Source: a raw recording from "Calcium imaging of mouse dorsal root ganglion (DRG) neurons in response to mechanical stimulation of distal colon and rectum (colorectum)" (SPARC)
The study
Mouse colorectum, spinal nerves and dorsal root ganglia (DRGs, T12 to S1) are kept alive ex vivo, still connected, in 32–34°C Krebs solution. The colorectum is distended (15 and 60 mmHg), sheared by fluid flow (20–30 ml/min) and then given chemicals, to characterise its sensory neurons and map them across ganglia.

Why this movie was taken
It is one of many recordings, not chosen for its content. It shows the T13 ganglion of a 19.7-week female, zymosan group (treatment not detailed), with mucosal shear as the stimulus according to the file name; "Lyr2" is unexplained, perhaps a focal layer. VGLUT2 sensory neurons express GCaMP6f (brighter when calcium rises); few serve the colon. Top: widefield fluorescence, reduced in size. Bottom: same field aligned, each spot's rise over baseline relative to its surroundings (black none, white 4%), lightly smoothed; it hides whole-field changes, and movement, focus shifts, debris or dust can light it up. 175 frames, 0–34.8 s, about 0.2 s apart, one kept in 12, so brief events can be missed. Stimulus onset and scale are not recorded; the record's frame rate and pixel size do not fit this file.

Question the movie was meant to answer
Do any neurons in this ganglion change their calcium signal during colorectal mucosal shear, and if so, where and when?

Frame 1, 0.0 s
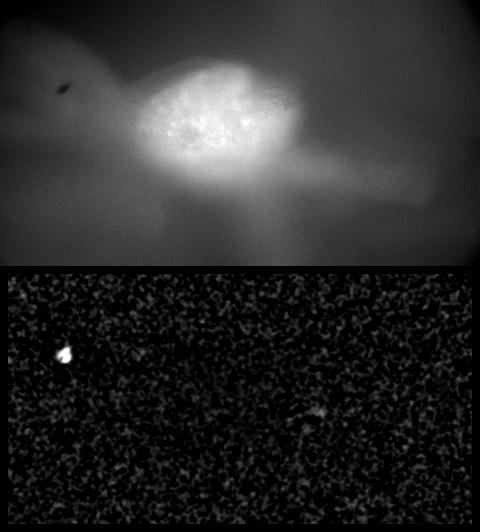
The T13 ganglion is a packed cluster of sensory cell bodies, each with one axon that splits: one branch runs out through the spinal nerve, in some cells to the colorectum, and the other enters the spinal cord through the dorsal root. When fluid shears the mucosa, sensitive endings depolarise and fire. Spikes travel toward the cord and can also invade the soma, where voltage-gated channels admit calcium and GCaMP6f brightens, typically rising within a fraction of a second and decaying more slowly. The experiment asks which somata report shear; in this thoracolumbar ganglion probably few, if any, because most neurons serve other targets. Zymosan, often used to inflame the colon, might sensitise those endings, but the treatment is not detailed here.

At the start, the ganglion glows with resting GCaMP6f, individual somata stand out on its surface, and dimmer nerve or root tissue leaves it at both ends. No soma shows a clear calcium rise: the ganglion's interior is at noise level in the relative-change map. The one strong signal lies outside the ganglion, on a dark speck over the neighbouring tissue, so it is most likely shifting debris rather than a neuron. A faint patch near the ganglion's margin and exiting nerve is too weak to call activity. Whether shear has begun is unknown.

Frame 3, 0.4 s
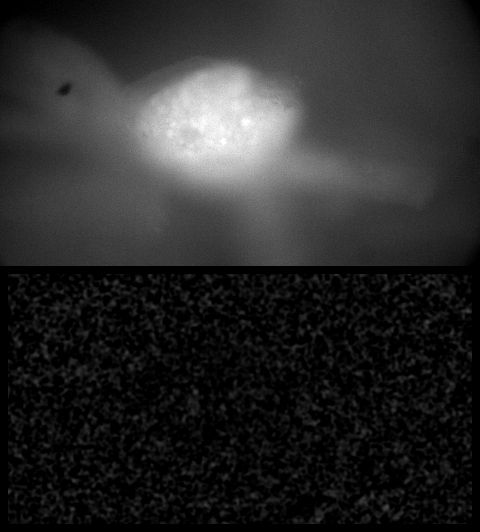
The sensory neurons stay at resting calcium over these 0.4 s: the somata keep their baseline GCaMP6f glow and none rises convincingly above the noise in the relative-change map. A barely visible smudge over the ganglion's cell bodies at 0.4 s is no larger than the surrounding flicker, so it is not a response.

The signal at the dark speck falls sharply by 0.2 s and is gone by 0.4 s, and the faint patch by the exiting nerve also fades by 0.2 s. The ganglion itself barely moves, by less than 0.2% of its length, while the speck starts slightly out of place and slips back. Loose objects settling in the bath therefore explain these signals better than calcium being cleared from cells or a shift of the whole ganglion. Silent somata fit a ganglion with few colonic afferents, but they would look the same if shear had not yet begun, so this says nothing yet about shear sensitivity.

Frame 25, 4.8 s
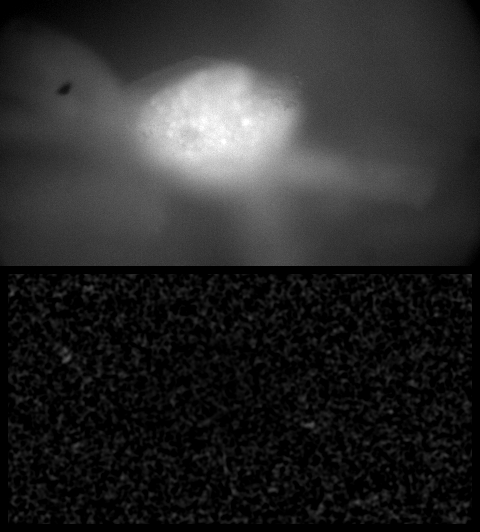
The ganglion's sensory neurons remain at resting calcium through 4.8 s: their somata keep the same baseline GCaMP6f glow, and none rises out of the noise in the relative-change map. The tissue is also almost motionless here, so movement is not hiding a response; these seconds give a resting baseline. Neurons deeper than the focused surface could still be missed.

The dark speck outside the ganglion lights up again, weakly, near 4.0 and 4.8 s. Its paired bright edges are what a slightly displaced object would give, and since the ganglion stays put, the speck is probably loose and moving by itself. A faint patch where the nerve leaves appears at 1.8 s, fades, and returns as a small spot at 4.8 s. It flickers by a few per cent from one frame to the next, and when it brightens its two flanks darken. That is what a small strand or membrane fluttering in the bath would do. A soma or axon filling with calcium would brighten without dark flanks, so this is probably not firing.

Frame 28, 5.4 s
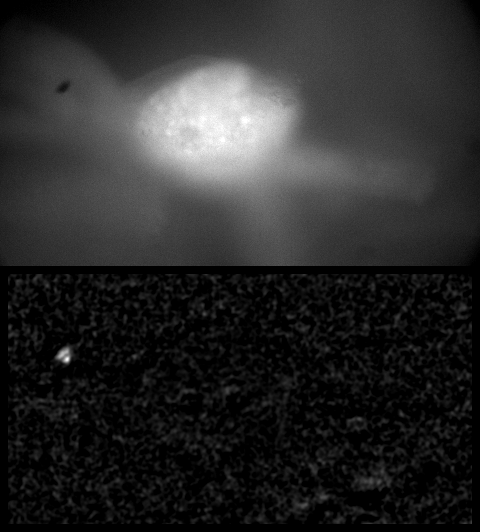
The sensory neurons still show no calcium response, but the tissue holding them has begun to move. After more than four still seconds, the ganglion, its nerve and the dark speck start to shift together at 5.0 s and are displaced by just over 1% of the ganglion's length at 5.4 s. The resting GCaMP6f pattern across the somata stays recognisable. A firing neuron would appear as a compact, cell-sized rise inside the ganglion, and none does; a weak arc among the somata grows only along with the displacement.

The speck's signal climbs through the same frames, and a weak diffuse patch along the nerve's lower edge by 5.4 s fits the motion better than axonal calcium.

So abrupt a start suggests that something was switched on. In shear recordings of two other mice the ganglion also starts to move at about 4.8 s, so this is probably fluid entering the colorectum and tugging on the attached nerve, although no log confirms it. Gut contraction is less likely, because the group's published bath contains nifedipine, which blocks smooth-muscle calcium channels (PMC6513768).

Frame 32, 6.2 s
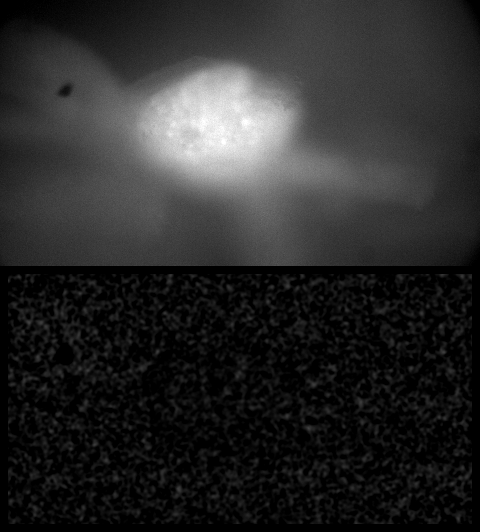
The sensory neurons remain at resting calcium as the first excursion ends, and by 6.2 s no soma stands out from the noise. A very faint spot among the somata is visible from 5.4 to 5.8 s and lost by about 6.0 s. It barely exceeds the flicker and rises and falls with the displacement, so I would not call it a response.

The ganglion, nerve and speck are furthest displaced at 5.4 to 5.6 s, part-way back by 5.8 to 6.0 s, and at 6.2 s have returned to their resting place or slightly past it. The speck's signal follows the same course, shrinking to a weak ring by 5.8 s and vanishing by 6.2 s, while the patch along the nerve's lower edge fades over the same time. Signal and position thus reverse together, which supports a mechanical cause over axonal calcium. The somata lose a little sharpness at the peak and regain it by 6.2 s, so a small focus or tilt change probably accompanies the sideways shift. If shear has begun, it has not yet raised calcium in any focused soma.

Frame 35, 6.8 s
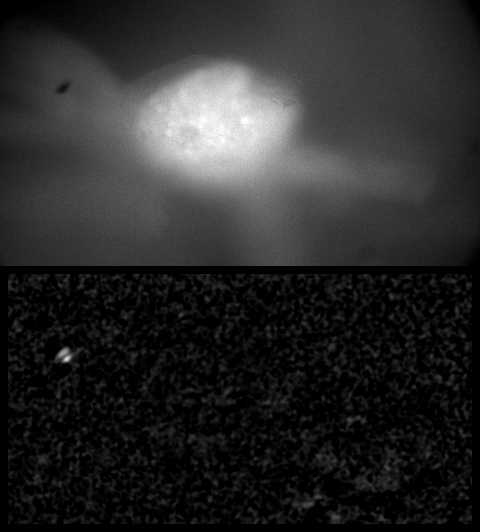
The sensory neurons stay at resting calcium while the tissue holding them makes another abrupt movement. From 6.2 to 6.6 s the ganglion is quiet, apart from a faint arc by the exiting nerve at 6.4 s, at the site that has flickered since before the tissue began to move. By 6.8 s the ganglion and speck have shifted together in the same direction as at 5.4 s, the speck looks narrower, and soma outlines become very slightly softer, as they would on leaving the focal plane. No soma brightens as a firing cell would.

The speck's split signal returns in that same step, with weak, diffuse patches in the tissue below the nerve. This repeats the 5.4 s pattern and strengthens the explanation by displacement with a little focus or tilt change. Without breathing or heartbeat in this ex vivo preparation, a pulsing flow tugging on the nerve is the likeliest driver, though the flow itself cannot be seen.

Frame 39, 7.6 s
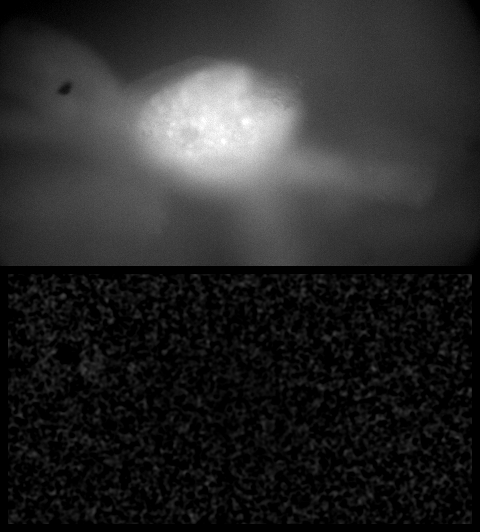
The sensory neurons still hold resting calcium, while the tissue completes a second mechanical excursion and settles. At 7.0 s, when the displacement peaks, a very weak, streaky brightening lies across parts of the ganglion. It spreads over many somata instead of filling one, and is essentially gone by 7.4 s as the ganglion returns, so displacement and refocusing explain it better than firing.

The dark speck and the patches below the nerve follow the same course: they are strongest at 7.0 s, weaker at 7.2 s and lost by 7.4 s. By 7.6 s the speck looks broader again, with only a faint haze beside it. This shared reversal, including in an object that is not a neuron, further weakens an axonal calcium reading.

The two excursions peak about 1.4 s apart and are nearly equal in size and direction. A pulsing flow through the colorectum would probably produce such repetition, but two events do not establish a rhythm.

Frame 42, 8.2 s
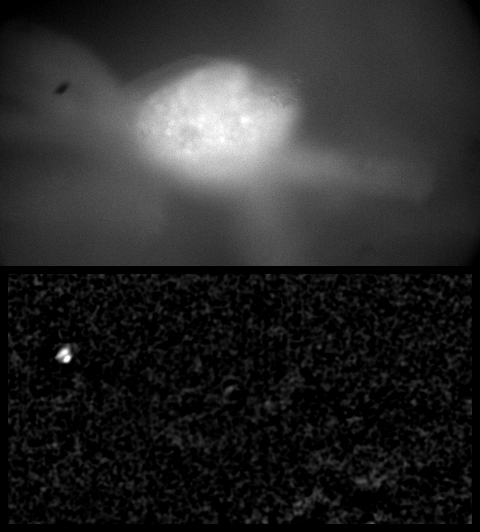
The sensory neurons still show no convincing calcium response, while the tissue goes through a third mechanical excursion. After a quiet frame at 7.8 s, the dark speck's split signal returns at 8.0 s and is strong by 8.2 s. By then the ganglion and speck have shifted together, as far as in the first two excursions, and the diffuse patches below the nerve have reappeared.

Within the ganglion, a faint arc follows the edge of what is probably one bright soma at 8.0 and 8.2 s, around a dark centre, and a compact, roughly cell-sized spot of about 1% lights up nearer the nerve. The second looks more like a neuron than anything so far. Both sites, however, also brightened weakly at the peaks near 5.6 and 7.0 s, so they follow the displacement. Bright somata moving against their darker neighbours would do this; firing locked to each pulse is possible in principle but would not favour an edge.

The excursions recur 1.2–1.4 s apart, which makes a pulsing flow more plausible, though still a guess.

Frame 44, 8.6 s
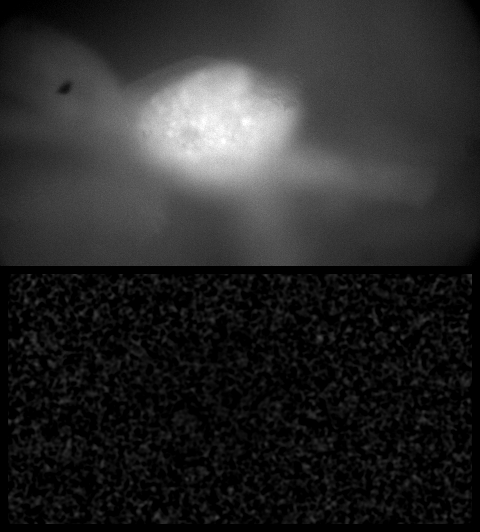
The sensory neurons remain at resting calcium as the third mechanical excursion ends, and the arc and spot noted among the somata now look like displacement rather than firing. Both weaken at 8.4 s and are lost by 8.6 s, the arc without ever filling a cell body. The dark speck's split signal and the patches below the nerve fade over the same two frames. Speed alone does not settle the matter, since in this kind of preparation GCaMP6f can follow single spikes up to about 4 Hz (PMC6513768). The stronger argument is that soma calcium would have no reason to follow the ganglion's position, or an object that is not a neuron.

By 8.6 s the speck looks broader again, and the ganglion has come most of the way back to its resting place. A very faint smudge over a darker patch among the somata barely exceeds the flicker, so I would not count it as a response.

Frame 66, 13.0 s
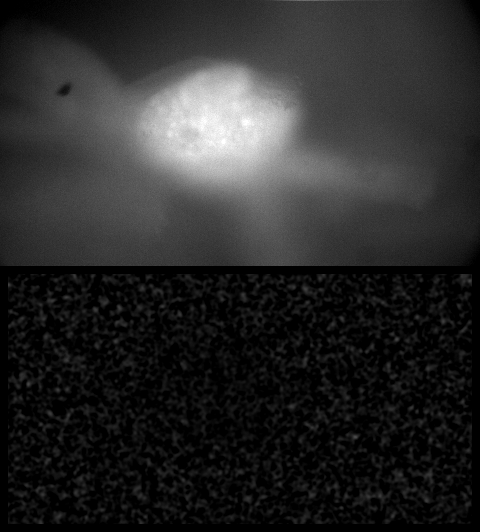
The sensory neurons keep their resting calcium while the tissue is tugged again and again. From 8.6 to 13.0 s no soma rises above the flicker in successive frames. Firing sustained for seconds should have left at least one cell body bright, so a strong, lasting shear response in the focused layer is unlikely here. In other recordings mucosal afferents answer light stroking with only a brief burst (PMC6288476), and a burst that short could still have been missed.

The ganglion and speck shift together at about 9.2, 10.0, 10.6, 11.4, 12.0 and 12.6 s. The excursions thus come faster, their spacing falling from about 1.2 to 0.6 s, and most are smaller than the first three. The speck and the patches below the nerve follow them and are quiet at 13.0 s. So steady a quickening suggests one driver changing speed, probably the flow, although with one frame kept in 12 a faster rhythm could be disguised as a slower one. The small spot at the nerve exit is bright at 9.0 and 9.4 s, but it also flickers when the tissue is still, so it does not report shear.

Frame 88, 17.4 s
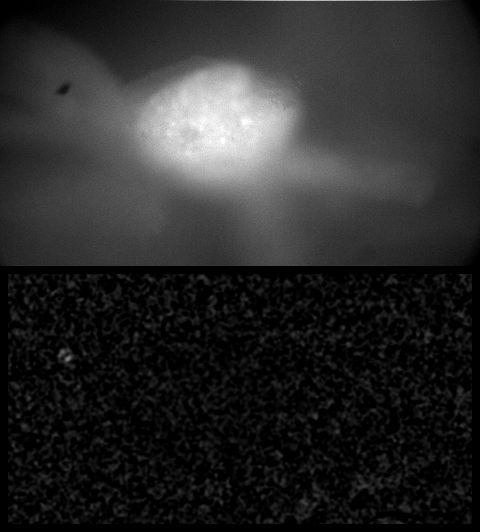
The sensory neurons inside the ganglion still hold resting calcium through 17.4 s, while the tugging continues. The ganglion is displaced at about 13.4, 14.0, 14.8, 15.6 and 16.6 s; the excursions stay close together at first, 0.6–0.8 s apart, then begin to space out. The speck's signal accompanies most of them, is strong at 16.6 to 16.8 s and is a weak split remnant by 17.4 s, with patches below the nerve again. The somata do not join in.

The small spot where the nerve leaves is visible at 14.4 s, weaker at 15.2 s and barely above the flicker by 16.0 s. That looks like a quick rise and slow fade, but between those moments it drops below its usual brightness and recovers, several times over, and its flanks change in the opposite sense. Its dips are also deeper than its rises, whereas calcium transients go up from a resting level. A loose strand or membrane fluttering in the bath explains this better than spikes in a marginal soma or axon.

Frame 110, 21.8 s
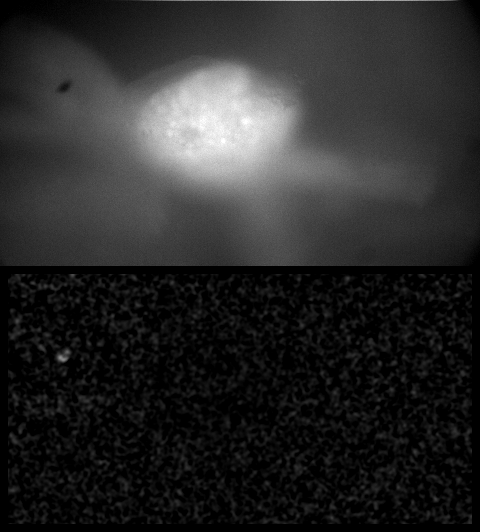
The sensory neurons still hold resting calcium, with no soma lit across successive frames, while the tissue around them keeps moving. The ganglion is displaced at about 17.6, 18.8, 20.0 and 21.4 s, so the excursions are now spreading out again, from about 1.0 to 1.4 s apart. The dark speck follows: it is dark at 18.2 s, strong at 18.8 s, nearly lost at 19.4 s, strong from 19.8 to 20.4 s, dark at 20.8 s, strong again at 21.4 s and fading by 21.8 s. Quickening and then slowing this smoothly fits a single driver, probably the flow through the colorectum, better than separate gut contractions, though sparse sampling could distort the apparent rate.

A small spot at the nerve exit returns at 21.0 s and is gone by 21.8 s. It lights while the speck is nearly dark and follows no excursion, as expected of something fluttering on its own. Nothing ties it to shear.

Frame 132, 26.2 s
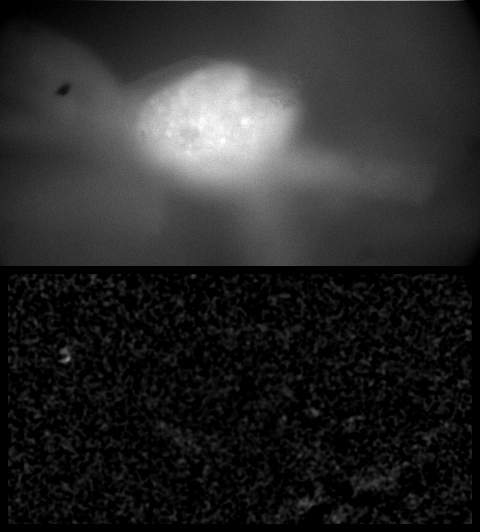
The sensory neurons still hold resting calcium, and no soma brightens across successive frames while the tissue keeps moving. The main displacements come near 23.0 and 24.6 s, and another is building at 26.2 s, so the excursions keep slowing, to about 1.6 s apart, and become less regular. A faint streak along the ganglion's lower margin appears at 24.8 s, is lost at 25.4 s and returns at 26.2 s. It follows the margin rather than filling a cell body, and comes and goes with the dark speck and the patches below the nerve, so it is most likely mechanical.

The speck goes dark at about 22.0 to 22.2 s, is lit unevenly from 22.4 to 23.4 s, weak near 24.0 s, strong at 24.8 s, gone at 25.4 s and weak at 26.2 s.

A small spot also appears at the nerve exit at 26.2 s, but a little to one side of the earlier one, which is dark at that moment. A bright patch that shifts between neighbouring places suits a strand being moved, not a fixed soma.

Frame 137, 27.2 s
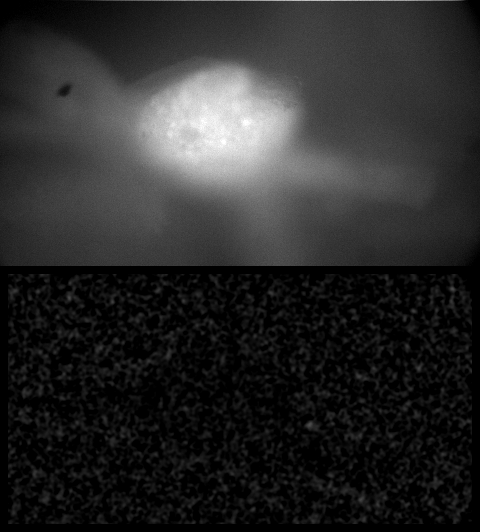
The sensory neurons still hold resting calcium as another mechanical excursion runs its course, and no soma fills with signal. The ganglion is furthest displaced at 26.4 s and back at its resting place by 27.0 to 27.2 s. The dark speck brightens from 26.2 s, stays strong from 26.4 to 26.8 s, and is lost by 27.2 s. The streak along the ganglion's lower margin and the patches below the nerve weaken slightly earlier, from 26.6 s, so parts of the tissue reverse at slightly different times, which fits a tilt or deformation better than a uniform focus change.

The spot at the nerve exit reaches its clearest at 26.4 s, almost 4% in a single frame at the displaced site, and is gone by 26.8 s. By 27.2 s a faint spot is back at the usual site instead. It peaks with the excursion and then swaps places, so a moving strand or tissue edge is the best explanation. Firing in a marginal soma or axon is now unlikely, and nothing links the spot to shear.

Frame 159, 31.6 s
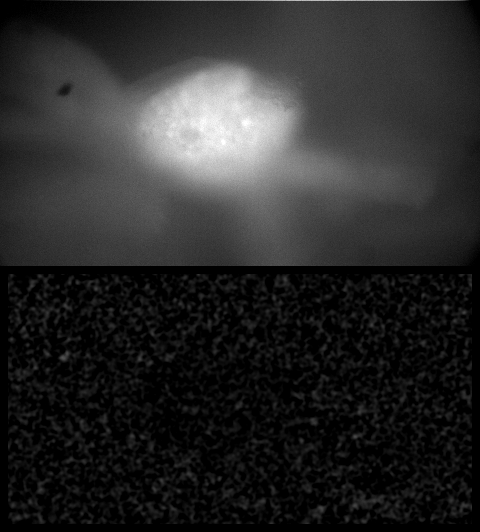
The tissue stops being tugged, and the sensory neurons still hold resting calcium. From 27.4 s the repeated excursions that began at 5.0 s are over: the ganglion stays almost perfectly still through 31.6 s, resting only slightly away from its starting position. A 22 s episode with so abrupt a start and end probably marks the shear stimulus. In shear recordings from two other mice the ganglion moves from about 4.8 s and returns to rest after 26 to 27 s, whereas two distension recordings of this ganglion show no such train. The flow itself is not logged here, so this remains an inference.

No soma rises above the flicker in this still stretch, so no neuron in the focused layer shows an obvious after-response to the end of flow, nor a lasting rise that motion was hiding.

The dark speck glimmers at about 29.0 and 30.6 s, weakly again at 31.6 s, without any ganglion movement. The nerve-exit site also keeps flickering in the raw view. Both therefore move, or appear to, without the ganglion, and neither follows the stimulus.

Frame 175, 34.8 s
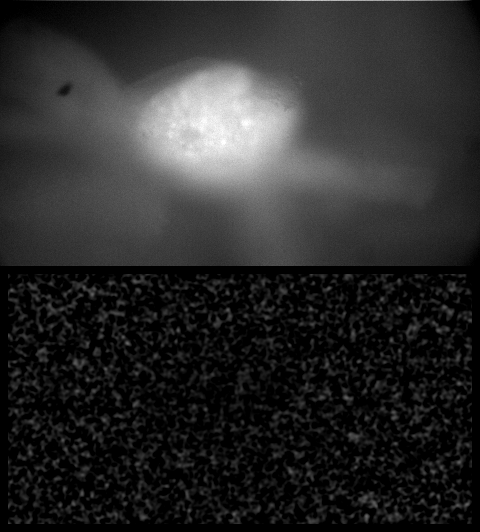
The sensory neurons end the recording at resting calcium. No soma brightens across successive frames from 31.6 to 34.8 s, and a barely visible spot among the cell bodies at 32.2 s, well under 1%, is lost by 32.6 s. The ganglion stays still throughout, so movement hides nothing here; the dark speck glimmers once more at 32.4 s and the nerve-exit site keeps flickering, both without it. At 34.8 s the flicker rises across tissue and background alike, as in the very first frame, so it comes from processing at the ends of the recording rather than a shared calcium rise.

Over the whole movie, no neuron in the focused layer gives a convincing calcium response, before, during or after the probable flow period from 5.0 to about 27 s. A soma-sized rise of 3% lasting half a second or more should have shown. This fits T13's splanchnic supply: in mouse, mucosal afferents are only about 4% of mechanosensitive splanchnic fibres, against about 25% of pelvic ones (PMC6288476). Deeper cells, smaller rises and single spikes could have been missed, and the effect of zymosan cannot be judged.

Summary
DRG neurons carry signals from the periphery to the spinal cord. Shear of the colorectal mucosa should depolarise sensitive endings; spikes reaching the soma open calcium channels, and GCaMP6f brightens. In this T13 ganglion, somata kept their resting glow from 0 to 34.8 s, and none showed a convincing cell-sized rise.

The tissue did move. The ganglion was almost still until 4.8 s, was tugged repeatedly from 5.0 s to about 27 s, and was still again from 27.4 s. Each pull displaced it by up to about 1% of its length; the pulls came about 1.4 s apart at first, 0.6–0.8 s apart around 12 s, and about 1.5 s apart at the end. A dark speck outside the ganglion, patches below the nerve, and faint arcs and spots among the somata lit up with these pulls, so displacement with slight refocusing explains them better than calcium. The speck also glimmered alone when the ganglion was still. A spot at the nerve exit, seen for example at 14.4 and 21.0 s, flickered throughout, with dark flanks, and is probably a fluttering strand.

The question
No neuron in the focused layer convincingly changed its calcium signal, so I can assign no place or time to a shear response. Shear onset is not recorded, but the 22 s episode of pulling probably marks it: two of three other shear recordings from this dataset show ganglion movement from about 4.8 s until 26–27 s, and the third, this ganglion at another focal layer, moves from 6.2 s. If so, the somata were silent before, during and after flow. The frames at 6.2, 8.6 and 34.8 s show no soma above the flicker; the brightness of the whole ganglion does not rise either, but falls by about 1%. A rise of 3% lasting half a second or more should have been visible, and an L6 ganglion recorded the same way shows many active somata, although some were active before its tissue moved. Single spikes, smaller rises and deeper cells could be missed. The silence fits known anatomy: T13 serves the splanchnic pathway, which in mouse has few mucosal afferents and no muscular-mucosal ones (PMC6288476). It does not prove that these neurons are insensitive to shear, and one recording cannot reveal any effect of zymosan.

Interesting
1. The pulling quickens and then slows smoothly. The movement is clear; its driver is not. Changing flow is likeliest, since the group's published bath contains nifedipine, which should quiet gut muscle (PMC6513768). Sparse sampling could disguise the true rate. Log flow and gut pressure at the full frame rate, and run the flow with the nerve cut.

2. The nerve-exit spot flickers even when the tissue is still, and its dips are deeper than its rises. I think it is a loose strand or membrane. Image it with a calcium-insensitive reference label, stop the bath flow, and test whether lidocaine on the nerve changes it.

3. Some somata glow steadily brighter than their neighbours. The difference is clear; it could reflect sensor expression, resting calcium or depth. Compare ratiometric calcium imaging with GCaMP immunostaining. The absence of visible spontaneous activity could mean quiet neurons or an unresponsive preparation; a final potassium challenge, or electrical stimulation of the nerve, would show whether these cells can respond.

